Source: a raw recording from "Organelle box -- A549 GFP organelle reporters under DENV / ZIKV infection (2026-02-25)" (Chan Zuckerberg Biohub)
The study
Live A549 human lung adenocarcinoma cells, each well carrying one GFP-tagged organelle marker, were imaged in 3D every 6 h on a spinning-disk confocal in two uninfected wells, one Dengue-infected well and one Zika-infected well. With this marker there are 18 uninfected, 9 Dengue and 9 Zika fields; fields of one well may overlap and are not independent replicates.

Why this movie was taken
It is one uninfected control field, well A2, for comparison with infected wells filmed with the same layout and fixed contrast. It was not chosen for what it shows and may be uneventful. Left panel: GFP-tagged MAP1LC3B, a marker for autophagosomes, as a maximum projection that may not span the cells' whole depth, shown with gamma 0.7; the brightest parts can saturate. Right panel: label-free phase of the same field, one plane, reconstructed from brightfield. No nuclear, membrane or infection channel is shown. Scale 0.352 µm per pixel, each panel about 210 µm wide. There are only 4 frames, at 0, 6, 12 and 18 h after the first, so cells can move, divide or detach unseen between frames. No correction for bleaching, drift or focus was added.

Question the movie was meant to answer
Without virus, how is the MAP1LC3B signal distributed in the cells, and do it, the cells' shape or their number change over 18 h?

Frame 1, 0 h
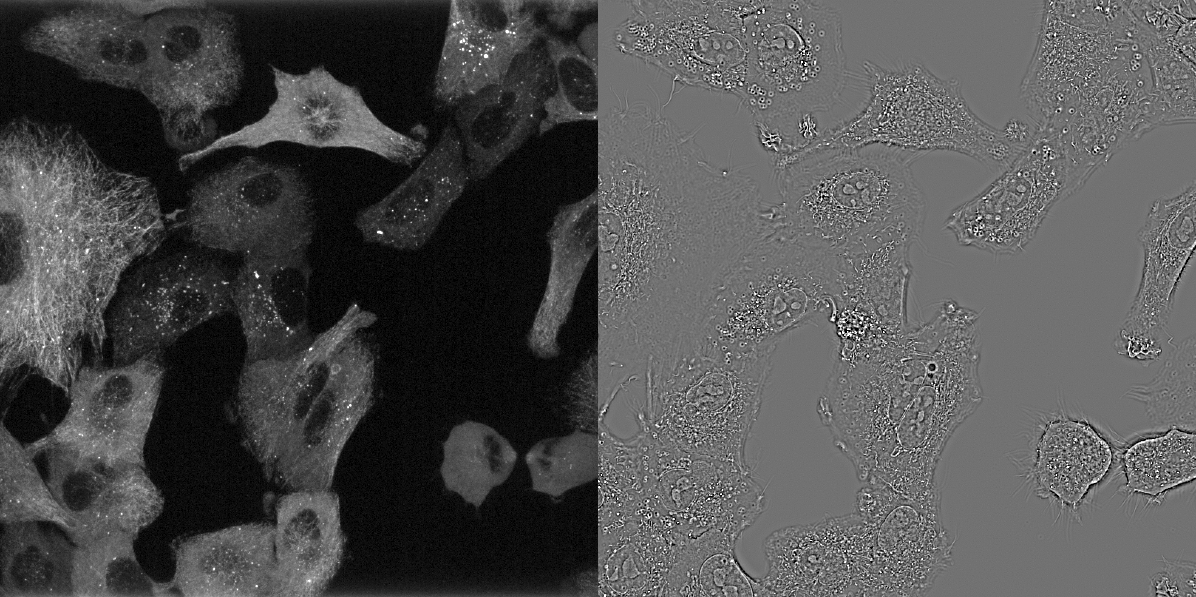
These A549 lung epithelial cells carry GFP-tagged LC3B, a protein that cycles between two pools. In other work, LC3B is mostly soluble until starvation, damage or basal turnover prompts its conjugation to phosphatidylethanolamine on growing autophagosomes, which then fuse with lysosomes. It was first identified as a microtubule-associated protein. This uninfected well tests how much that distribution drifts without virus.

At the start the cells are attached, spread and in very different LC3B states. Most hold a diffuse cytoplasmic pool, with darker nuclei. Several also concentrate LC3B into puncta beside the nucleus, consistent with basal autophagosomes, although puncta alone cannot separate active turnover from slow clearance or protein aggregates. The large, flat cell at the edge instead shows a dense fibrous network reaching its margin, probably LC3B bound along microtubules.

The population is probably cycling. In the triangular cell, fibres radiate from the centre of a dark, lobed zone and phase shows no clear nuclear outline, suggesting an early mitotic spindle with chromosomes around it, though the cell has not rounded up. Two small, compact cells meet at a narrow junction and bear fine fibres resembling retraction fibres; they are probably recent daughters, with smooth LC3B signal and few puncta. Open substrate leaves room to spread.

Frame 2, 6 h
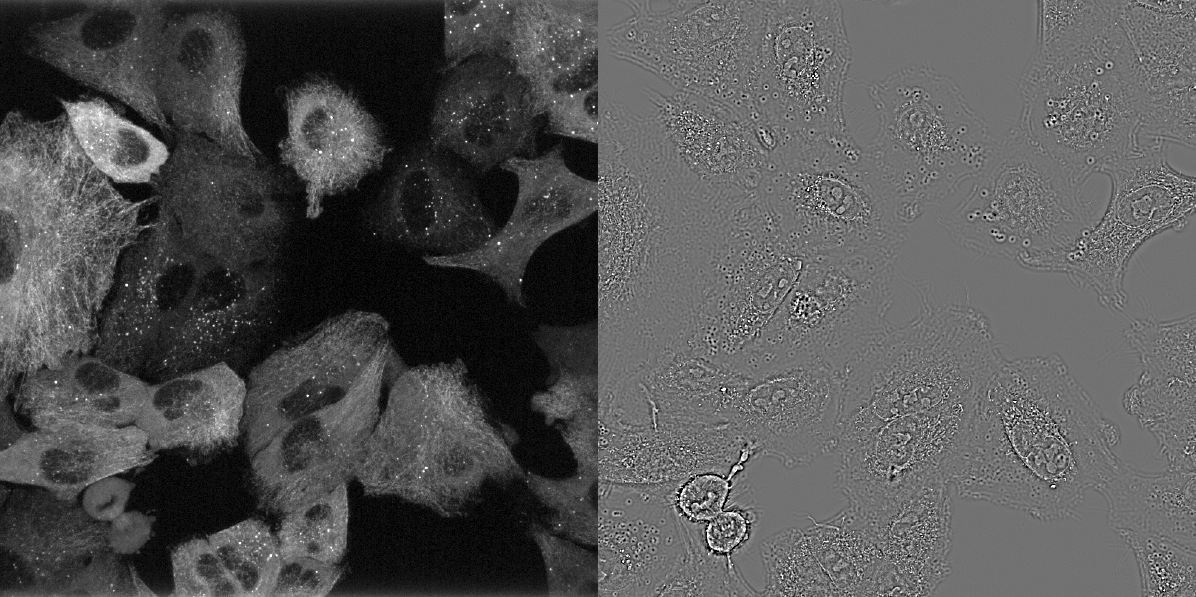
The cells kept spreading, migrating and probably dividing, while LC3B mostly kept its cell-to-cell differences. The triangular cell is gone. One LC3B-bright cell now stands almost where its centre was, and a brighter one, by about a third, lies roughly 70 µm away beside the large flat cell. They may be its daughters, which would support the spindle reading, but one would have travelled far and a newcomer cannot be excluded. Both have clear nuclei and puncta; the cell that stands in place has a fine fibrous margin and a tail, so it has probably organised interphase microtubules.

The compact pair has also left its junction. A broad cell with a fibrous LC3B network now occupies that area. It may be one of the pair, flattened after division, or the fibrous neighbour that stood at the edge. Lower down, two round, refractile cells touch and trail fibres onto the substrate, consistent with late cytokinesis, although detachment or death cannot be excluded.

The two dim central cells moved together and spread into the gap below, keeping puncta beside their nuclei in nearly the same number. Basal autophagosome formation and clearance may be near balance there, though these snapshots cannot measure flux. The large flat cell retains its network.

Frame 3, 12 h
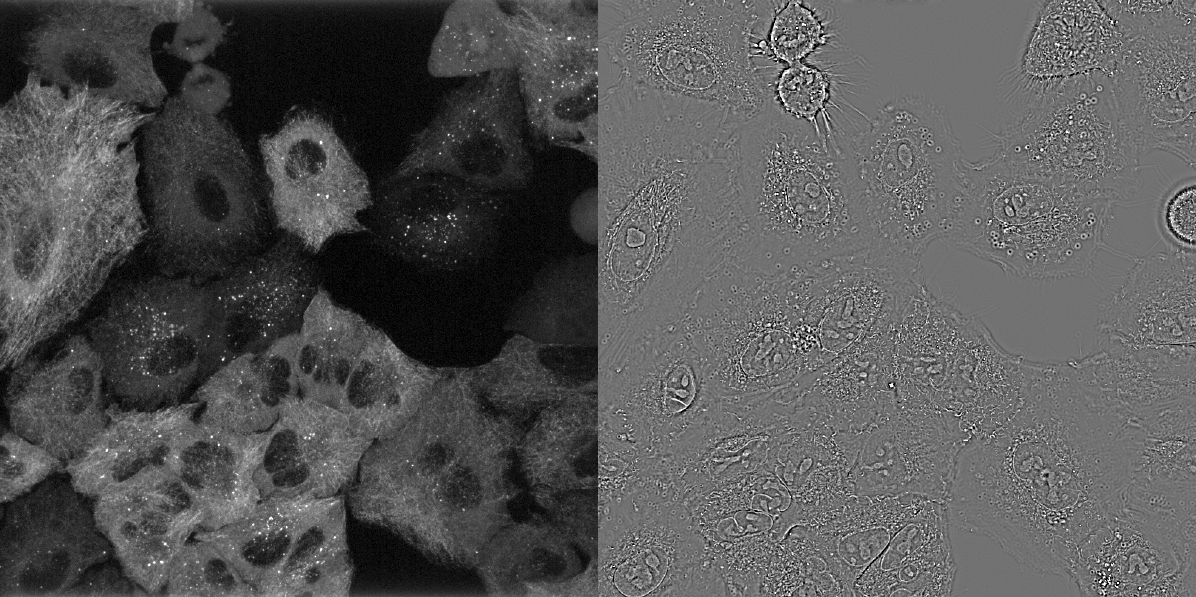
The uninfected cells kept moving, dividing and closing open substrate, while LC3B remained mostly divided into the same cell-specific patterns. The lower cells advanced and packed together, filling the gap between their two groups. The round pair seen there at 6 h is gone with no obvious remains; respreading after division is plausible, but its cells cannot be traced.

Three sites now look mitotic. A round, touching pair with retraction fibres and smooth LC3B sits at the top, probably in late division. Near the upper right, a compact cell bordered by retraction fibres has lost its nuclear exclusion of LC3B, and phase shows rod-like bodies arranged radially inside it, so its nuclear envelope has probably broken down. Its LC3B is mostly smooth, with scattered puncta. A lone spherical cell at the right edge, about 20 µm across and still tethered by fibres, may also be in mitosis or detaching.

Several crowded cells have deeply lobed or paired nuclei. Some were already lobed at the start, so this is not all new.

The two dim central cells keep their perinuclear puncta. In one dim cell to their upper right the puncta have gathered beside the nucleus, but they are about as numerous as at 6 h, so LC3B structures were probably repositioned rather than added. The large flat cell shifted inward, retaining its fibrous network. One bright presumed daughter remains identifiable; its sister cannot be followed.

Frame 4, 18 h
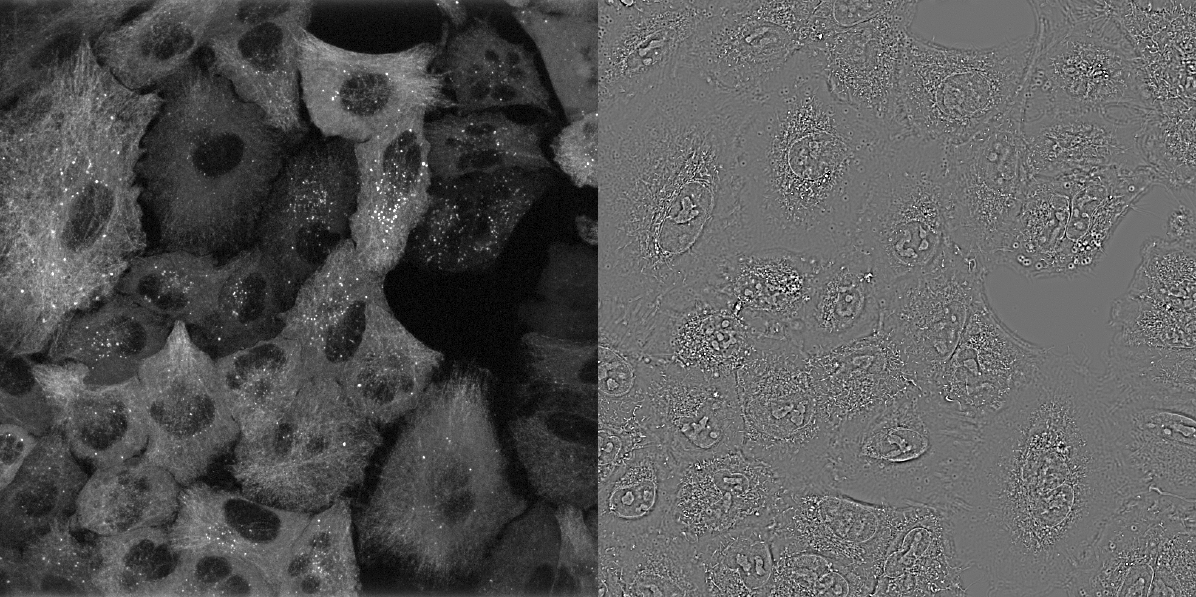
The uninfected cells kept spreading and crowding, closing most of the upper gap, while LC3B still differed mainly from cell to cell. The round pair at the top is gone, and two flattened cells with interphase nuclei and scattered puncta now lie nearby. They are probably its respread daughters, though their tracks are unseen. The compact mitotic-looking cell near the upper right is also gone. Two dim flat cells now lie just below its site, each with several separate dark nuclear compartments, at least five in one. They may be its daughters, with lobed or fragmented nuclei after an imperfect division, or its dim neighbours. The lone round cell at the edge is replaced by a small rounded body; its fate is unclear.

One dim central cell has probably moved up, keeping its puncta beside the nucleus. Below it, several smaller dim cells with similar puncta occupy the pair's former area, so the other may have divided or neighbours may have moved in.

Where one nucleus with a single dense puncta cluster stood at 12 h, phase now shows two nuclei pressed together with puncta on both sides. Puncta there have nearly doubled, which keeps the number per nucleus about the same. The cell may have divided or become binucleate, or a neighbour may have joined it; this is not clear evidence for induction or clearance. A narrow, LC3B-bright cell carries many puncta, but its uncertain ancestry prevents calling this induction.

The large flat cell keeps its fibrous network. Over 18 h the cells became more crowded, with no uniform LC3B shift; autophagic flux remains unmeasured.

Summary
Free LC3B is soluble; in other work, lipid-conjugated LC3B marks autophagosomes, and the protein can also bind microtubules. These uninfected A549 cells showed both kinds of pattern on a diffuse cytoplasmic background: puncta, often beside the nucleus, and fibrous networks, clearest in the large flat cell, which kept its network from 0 to 18 h.

Meanwhile the cells migrated, spread and probably divided. The triangular cell with spindle-like LC3B fibres at 0 h was replaced at 6 h by a bright cell near its position and a brighter one about 70 µm away, possibly its daughters. A compact pair at 0 h and round, touching pairs at 6 and 12 h look like late divisions. At 12 h another cell had lost nuclear exclusion of LC3B and looked mitotic. None was followed through separation, but flattened cells near the top pair's site at 18 h fit respreading. Crowding rose as the lower cells packed together by 12 h and the upper gap largely closed by 18 h. Puncta persisted in the dim central cells, consistent with basal autophagy, although formation and clearance rates were not measured.

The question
The movie answers this partly. All four frames show LC3B unevenly distributed: mainly cytoplasmic, with darker interphase nuclei, variable puncta and fibrous networks in some cells. It did not shift uniformly over 18 h: average brightness within cell-covered area varied by less than 10%. One dim cell gathered its puncta beside the nucleus at 12 h without gaining any; at 18 h two nuclei stood there with about twice the puncta, so the number per nucleus hardly changed. The puncta-rich narrow cell at 18 h has no secure ancestry. Shape changed with spreading, rounding and packing. Cells covered about 58% of the field at 0 h and 90% at 18 h. Cell number rose, by eye, from about 27 whole or partial cells to about 40, through probable division plus possible immigration. Six-hour gaps, one field and uncorrected brightness prevent reliable lineages, death rates or flux estimates.

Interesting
1. LC3B forms fibres in some cells and a spindle-like array at 0 h. It may bind microtubules, with expression level deciding how visibly. Yet visible microtubule labelling was described as undocumented for conventionally tagged proteins of the GABARAP/ATG8 family to which LC3B belongs (PMC11864619), so the tag or expression level may matter. I am moderately confident for the network, less so for the spindle. Test with a tubulin dye, nocodazole and a lipidation-defective LC3B mutant, and compare endogenous LC3B to check for a tag effect.

2. The compact and round pairs have smooth LC3B and few puncta, whereas the mitotic-looking cell at 12 h still carries scattered puncta. In other work autophagosome synthesis is repressed at mitotic onset and restored after division, while LC3 puncta can persist for about 30 min (PMC7138195). Old puncta clearing through mitosis would fit both, but rounding could also blur puncta. Confidence is low. Test with minute-scale imaging, a DNA marker and short-lived early markers such as ATG13 or WIPI2, since LC3 is a poor readout during mitosis.

3. Several cells have lobed or multiple dark nuclear compartments from 0 h onward, with at least five in one cell at 18 h, and phase confirms paired or notched nuclei in some. These could reflect failed cytokinesis, mitotic errors, normal A549 irregularity or overlapping cells. I am confident of the appearance, not its cause. Test with DNA, lamin and membrane markers, and track lineages at lower and higher densities.

